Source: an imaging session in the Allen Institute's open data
# A fading boost from running and a change of cells when the eye moves, in deep layer 2/3 of mouse visual cortex

This mouse ran in long, fast bouts and then stood still for minutes, holding its eye in one position after another. Its habits exposed things that an average over trials would hide.

Running did not set the excitatory cells of its visual cortex to one higher gain. In front of a blank screen it more than halved their rate of calcium transients. In front of an image it roughly doubled their activity at first, and much of that boost drained away within a minute while the mouse ran on. At rest, an eye movement of about 10° handed a small grating to a largely different set of cells. Yet well-tuned cells kept their preferred orientation to within a few degrees over 45 minutes. What a cell prefers was stable. Whether it fired depended on the eye, the legs and the previous minute.

## The circuit and the experiment

Primary visual cortex receives the thalamic image mainly in layer 4, which passes it up to layer 2/3. There, pyramidal cells combine it with horizontal input from their neighbours, feedback from higher areas and signals about arousal. Inhibitory cells, which were not visible here, control much of that mixing.

This session from the Allen Institute's V1 Deep Dive project imaged six planes, 242 to 322 µm deep, about six times a second for an hour. That depth should span lower layer 2/3 and the approach to layer 4, although no anatomical marker confirms the border. The mouse was a 116-day-old male whose excitatory neurons carried the calcium indicator GCaMP6s. Many cells appeared in several planes, so 3,051 outlines reduce to 1,771 distinct cells.

The mouse was head-fixed, had no task, and ran for 46% of the time, typically at 40 cm/s. It saw drifting gratings that either filled the screen or were confined to a 30° patch. It also saw flashed light and dark squares, flashed photographs, a 30-second movie and five minutes of grey. Each kind of image came in two well-separated blocks. The first block of photographs used 12 of the 118 shown in the second.

The standard results hold. Of all cells, 74% distinguished among gratings, 67% followed the movie reliably, and 38% had a receptive field that the squares could map. About two thirds of those fields were centred inside the patch. Below, "activity" means a cell's fluorescence above its resting level, in percent, after removing the glow of the surrounding fibres (the neuropil). Responses to single presentations also discount the indicator's slow decay. A "transient" is a single calcium event that stands clear of the noise.

## 1. Running quiets the cells on grey and amplifies them on images

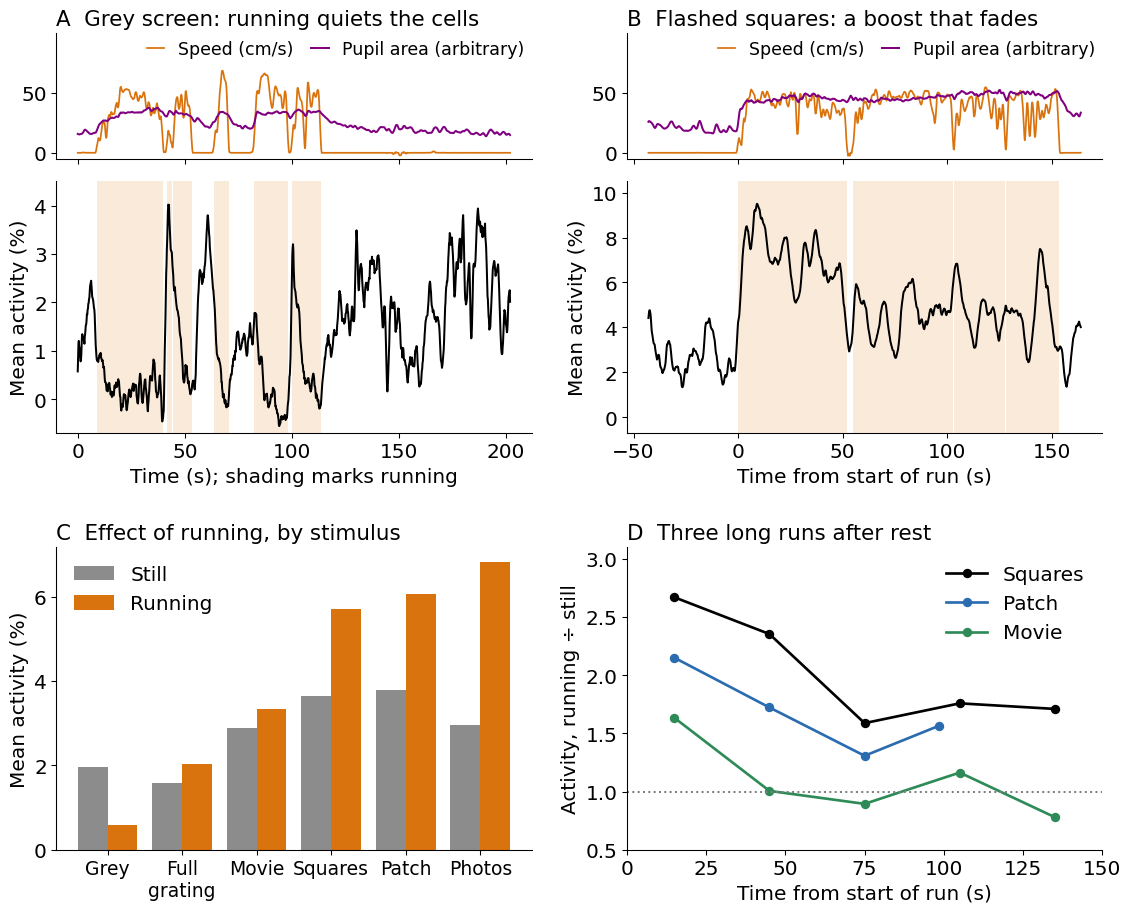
On the grey screen, the average cell produced 0.86 transients a minute at rest and 0.37 during running. Mean activity fell from 2.0% to 0.6% (panels A and C). Of the 445 cells active enough to judge, 81% fired less when the mouse ran. The grey period held only 80 seconds of running, but three short grey gaps elsewhere in the hour, during which the mouse also ran, gave similarly low rates of 0.24 to 0.41. The drop remained with eye position matched, and with or without removal of the neuropil.

With an image on the screen, the sign reversed. Running multiplied mean activity by 2.3 for photographs and by 1.6 for both squares and the patch. It did much less for full-screen gratings (1.3) and the movie (1.2). This ranking partly reflects timing, because running during photographs never lasted beyond 40 seconds, while the boost is still large. Together, the quieting and the boost made a stimulus stand out far more from the background. Squares raised the transient rate 1.9-fold over grey in the resting mouse and 6.5-fold in the running one.

The boost did not belong to a fixed class of running cells. How much a cell gained under one stimulus said little about how much it gained under another, with correlations of 0.04 to 0.28.

Other work shows that the effect of running depends on context. Pakan and colleagues (2016) found that excitatory cells gain from running during visual stimulation but hardly at all in darkness, where most parvalbumin inhibitory cells are still recruited. Outright suppression is not universal: Ayaz and colleagues (2013) saw spontaneous firing rise. A plausible account here is that running increases both inhibition and the effectiveness of visual input, and on a blank screen only the inhibition has anything to act on. Running and pupil dilation went together, so this session cannot separate movement from arousal.

## 2. The boost fades while the mouse keeps running

The clearest case was a run of two and a half minutes during the flashed squares (panel B). Activity jumped from 2.6% at rest to 7.8% in the first 20 seconds, then settled at 4.6% after a minute. The decline had a time constant of about 30 seconds. The mouse was still running at around 40 cm/s, and its pupil was slightly wider than at the start. Transient rates and the neuropil declined too.

Two other long runs behaved alike (panel D, in 30-second steps). During the patch, activity fell from 7.4% to 4.5%, although a slow drift of the eye could explain up to half of that fall. During the movie, activity in the first 20 seconds was 2.2 times the resting response to the same scenes, and after a minute it was back near the resting level. Across ten runs that followed at least 15 seconds of rest, the median initial boost was twofold. All eight that could be followed into a second 20 seconds had weakened by then, by 10 to 43%.

The simplest explanation would be that the arousal signal itself wears off. Two moments argue against it, unless a new stimulus renews arousal. When the squares began after four minutes of mostly running, they drove the cells to 7.8%, just as at the start of a fresh run. When the patch first appeared after nearly five minutes of running, it drove them to 10.3%. A change of stimulus thus found the boost intact. Nor did the cells simply tire of any stimulus. In the resting mouse, activity held steady through the first 150 seconds of squares and did not fall during photographs.

My guess is that running raises the drive to whichever cells the stimulus suits, and that those cells or their input synapses then adapt to the higher drive. A new stimulus would recruit unadapted cells. However, weakly and strongly driven cells lost similar shares of their activity during the squares, 35 to 45%, which a shared fall in gain would also produce. Voltage imaging has shown that running first depolarises and then hyperpolarises visual cortex (Shimaoka and colleagues, 2018). The fading may also be part of why the movie and full-screen gratings gained so little on average, since the mouse ran through much of both. The evidence rests on a handful of runs that the mouse chose for itself.

## 3. A glance changes which cells respond

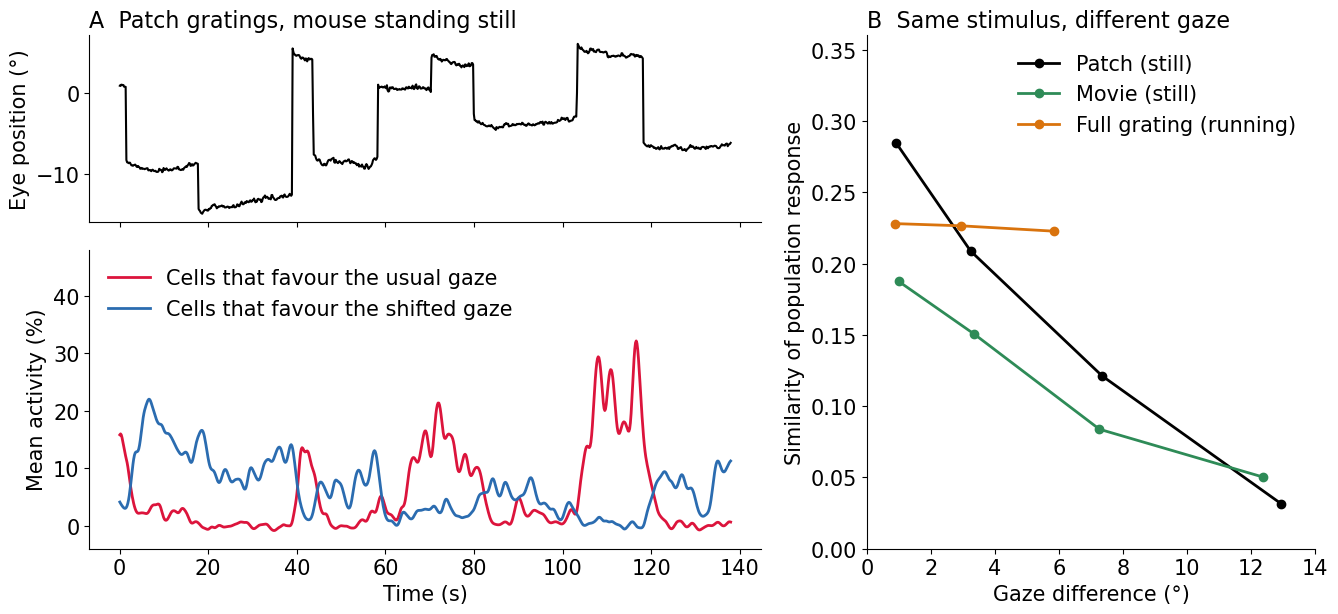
While it stood watching the patch, the mouse shifted its eye about once every 25 seconds, typically by 9°. Receptive fields moved across the screen with the eye, and that displacement supplies the approximate scale in degrees used here.

Eye position affected the patch responses of 19% of cells, against about 1% by chance. Some favoured the usual gaze and others a gaze shifted to one side. Groups identified in the first patch block behaved the same way 35 minutes later (panel A). The 49 cells in the first group responded with 17% activity near the usual gaze and 1% at the shifted one. The 111 cells in the second group did the reverse, at 1.5% and 12%.

The population pattern showed the effect too (panel B). With every cell weighted equally, two presentations of the same patch to the resting mouse evoked patterns that correlated at 0.28 when gaze differed by less than 2°. The correlation was 0.12 at 5 to 10° and 0.03 beyond 10°. Two presentations shared 44% of their firing cells at the same gaze and 16% beyond 10°. Pupil differences did not account for this, and 35 minutes of elapsed time changed the pattern only as much as a 2° eye movement. Movie responses also depended on gaze, falling from 0.19 to 0.05. Full-screen gratings look much the same wherever the eye points. During running, their patterns stayed near 0.23 over the 6° range available.

The likely cause is therefore mostly optical: the eye slides the patch and its edge across receptive fields. The two groups' fields lay about 9° apart, in the direction this predicts. Two observations fit less neatly. The groups were intermingled in the tissue, and position in the cortical map of visual space barely predicted a cell's preferred gaze. The shifted-gaze cells were also more active at that gaze on plain grey, 4.6% against 2.5%. They may see something fixed, such as the screen's border, or receive a true eye-position signal.

Information about motion partly survived the change. Patterns from the usual gaze identified which of 12 directions was shown on 57% of 23 far-shifted trials, compared with 94% near the usual gaze and 8% by chance.

## 4. Surround suppression weakens over 80 µm of depth

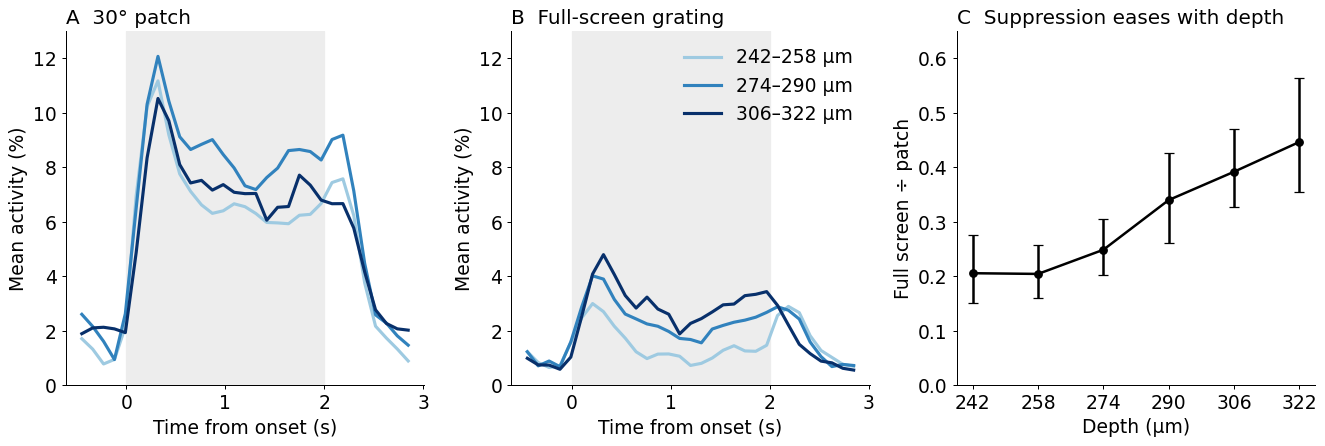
Enlarging the grating made the circuit quieter. With the mouse running in both cases, the patch evoked 7.9% mean activity while it was on, and the full-screen grating only 2.4%. The patch was the better stimulus for 77% of cells. The two sizes came in separate blocks, but fading does not explain the whole gap, because the patch late in a long run (6.2%) still beat the first ten full-screen gratings of the session (4.0%).

This suppression by the surround eased with depth, mostly below 274 µm. Full-screen activity was 0.21 of patch activity at 242 µm and 0.45 at 322 µm (panel C, with 95% intervals), so the surround removed about 80% of the activity at the top and 55% at the bottom. The patch drove the top and bottom pairs of planes about equally, at 7.3% and 7.6%, while full-screen activity doubled from 1.5% to 3.2%. Upper cells answered a full-screen grating for about half a second, sank almost to baseline, and rebounded when it ended. Deeper cells kept responding throughout.

The gradient appeared in both blocks, in transient counts and, less regularly, among the cells best centred on the patch. Noise was the same at all depths, and the neuropil showed a smaller rise. Deeper cells were also more active on grey, but allowing for this still left a doubling. The share of cells that preferred the full screen stayed between about a fifth and just over a quarter, so depth changed the size of responses more than the number of such cells.

The probable mechanism is known from other work. Somatostatin inhibitory cells in layer 2/3 pool horizontal excitation over a wide area and suppress pyramidal cells when a stimulus is large (Adesnik and colleagues, 2012). Cells nearer layer 4 may get more direct feedforward drive relative to that inhibition. Running has been reported to weaken surround suppression (Ayaz and colleagues, 2013), which this session cannot settle. The ratio was about a third in both states, but only during running did the full screen lift mean activity above its level on grey. Just 22 full-screen trials occurred at rest.

## 5. The same images bring back the same cells

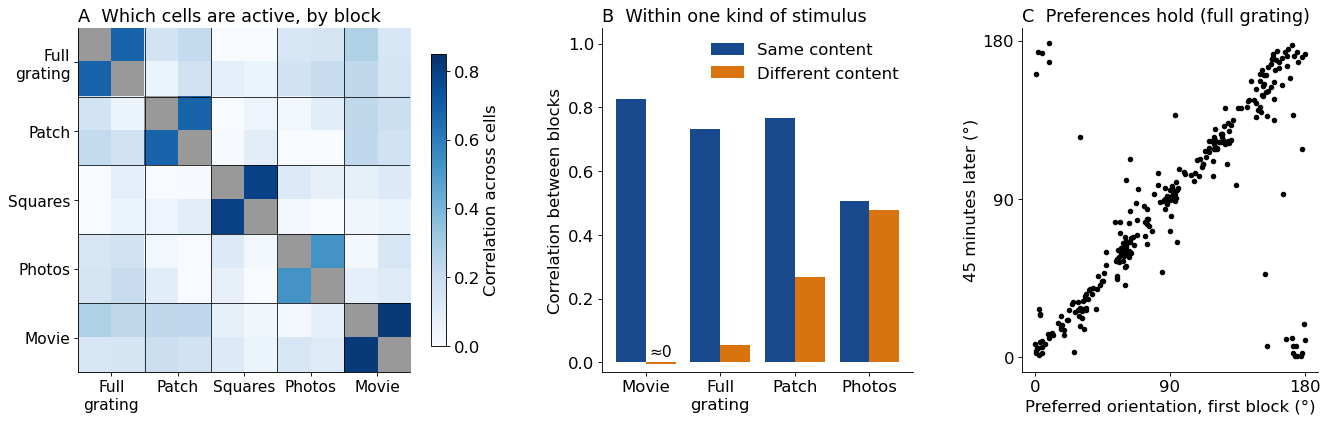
The cells that were busy during one kind of stimulus were mostly not the ones busy during another (panel A). Across cells, mean activity correlated at 0.53 to 0.83 between two blocks of the same kind, 15 to 45 minutes apart. Between different kinds, the median correlation was about 0.1. Of the most active tenth of cells in one block, 42 to 64% were again in the top tenth when that stimulus returned. For a different kind the figure was typically 18%, where chance gives 10%. Behavioural state does not explain the division. The two blocks of squares agreed at 0.80, though the mouse rested through one and ran through half of the other.

These sets mostly belonged to particular images rather than to kinds of stimulus (panel B). Each half of the movie brought back its own cells half an hour later, at about 0.8, but the two halves recruited unrelated sets, with a correlation near zero. Full-screen gratings agreed at 0.73 for the same range of orientations and about 0.05 for the perpendicular range. Patches gave 0.77 and 0.27. Flashed photographs were the exception: the 12 pictures of the first block agreed as well with the 106 others (0.48) as with their own return (about 0.5).

Preferences were stable as well (panel C). Among about 290 cells clearly tuned to full-screen gratings in the first block, preferred orientation had moved by a median of 4 to 5° after 45 minutes, and 95% stayed within 30°. Interleaved trials from the same periods differ about as much, which leaves little room for drift. Peak responses were about 30% smaller the second time, probably in part because these cells were chosen for responding well the first time.

A likely basis is that each cell needs a particular combination of size, timing and pattern to cross threshold, set by wiring that changes little in an hour.

## 6. Events are rare, and cells share little of their variability

The median cell produced 1.3 transients a minute, and nine in ten cells lay between 0.4 and 3.0. A typical transient raised fluorescence by 47% and halved in about a second. One in a hundred exceeded 250%. These events probably reflect bursts, with many single spikes going unseen.

In the running mouse, a single patch evoked a transient in 9% of cells and a full-screen grating in 3%. Even a tuned cell's best grating evoked one on only 42 to 46% of presentations. Yet over the hour the work was widely spread: the most active tenth of cells supplied only 23% of all transients. These cells took turns, although any that stayed silent were probably never detected.

Trial-to-trial fluctuations during full-screen gratings correlated at only about 0.01 between an average pair. Measurement noise pushes that value down, and removing less neuropil raises it to 0.02 or more. The most similarly tuned pairs reached 0.04, while distance made almost no difference. This fits the known tendency of similarly tuned cells to connect and to share input. During the patch, the two strongest shared patterns held 8% of the variability, and both tracked gaze and running, with correlations of 0.4 to 0.7 in size.

On grey, the resting circuit did fluctuate as a whole, with swings four times larger than independent cells would produce. Running lowered the mean pairwise correlation from about 0.008 to 0.004. Arousal may damp the collective fluctuations of quiet wakefulness, but rarer firing alone would also lower the correlation.

## 7. The movie paced the mouse

Influence also ran from vision to behaviour. Over 30 repeats of the movie, the mouse was slow about 11 seconds into the clip, at a mean of 13 cm/s, and its eye tended to move aside at the same moment. About four seconds later it was running at a mean of 36 cm/s. The eye movement and the surge appeared in both blocks, half an hour apart. The preceding dip was clear only in the first, because in the second the mouse was already slow. Position in the clip explained 12% of the variance in speed. Randomly shifted repeats gave typically 2% and never more than 7%.

The movie's frames were not available, so the trigger is unknown. A change in visual motion that prompts a reflexive halt is one guess. Running and gaze both reshape these cells' responses, so part of what repeats with the movie may be the cortex's response to the animal's own repeated reaction.

## What the session shows

In this one mouse, excitatory cells near the bottom of layer 2/3 held stable preferences, while their participation changed from moment to moment. The surround held them down, most strongly in the upper planes. Eye position chose among them when the image varied from place to place. Running more than halved their background activity and gave the chosen cells a boost that was largest in its first half-minute. Those effects are measured. The roles of inhibition and adaptation are inferences, because neither inhibitory cells nor synapses were observed.

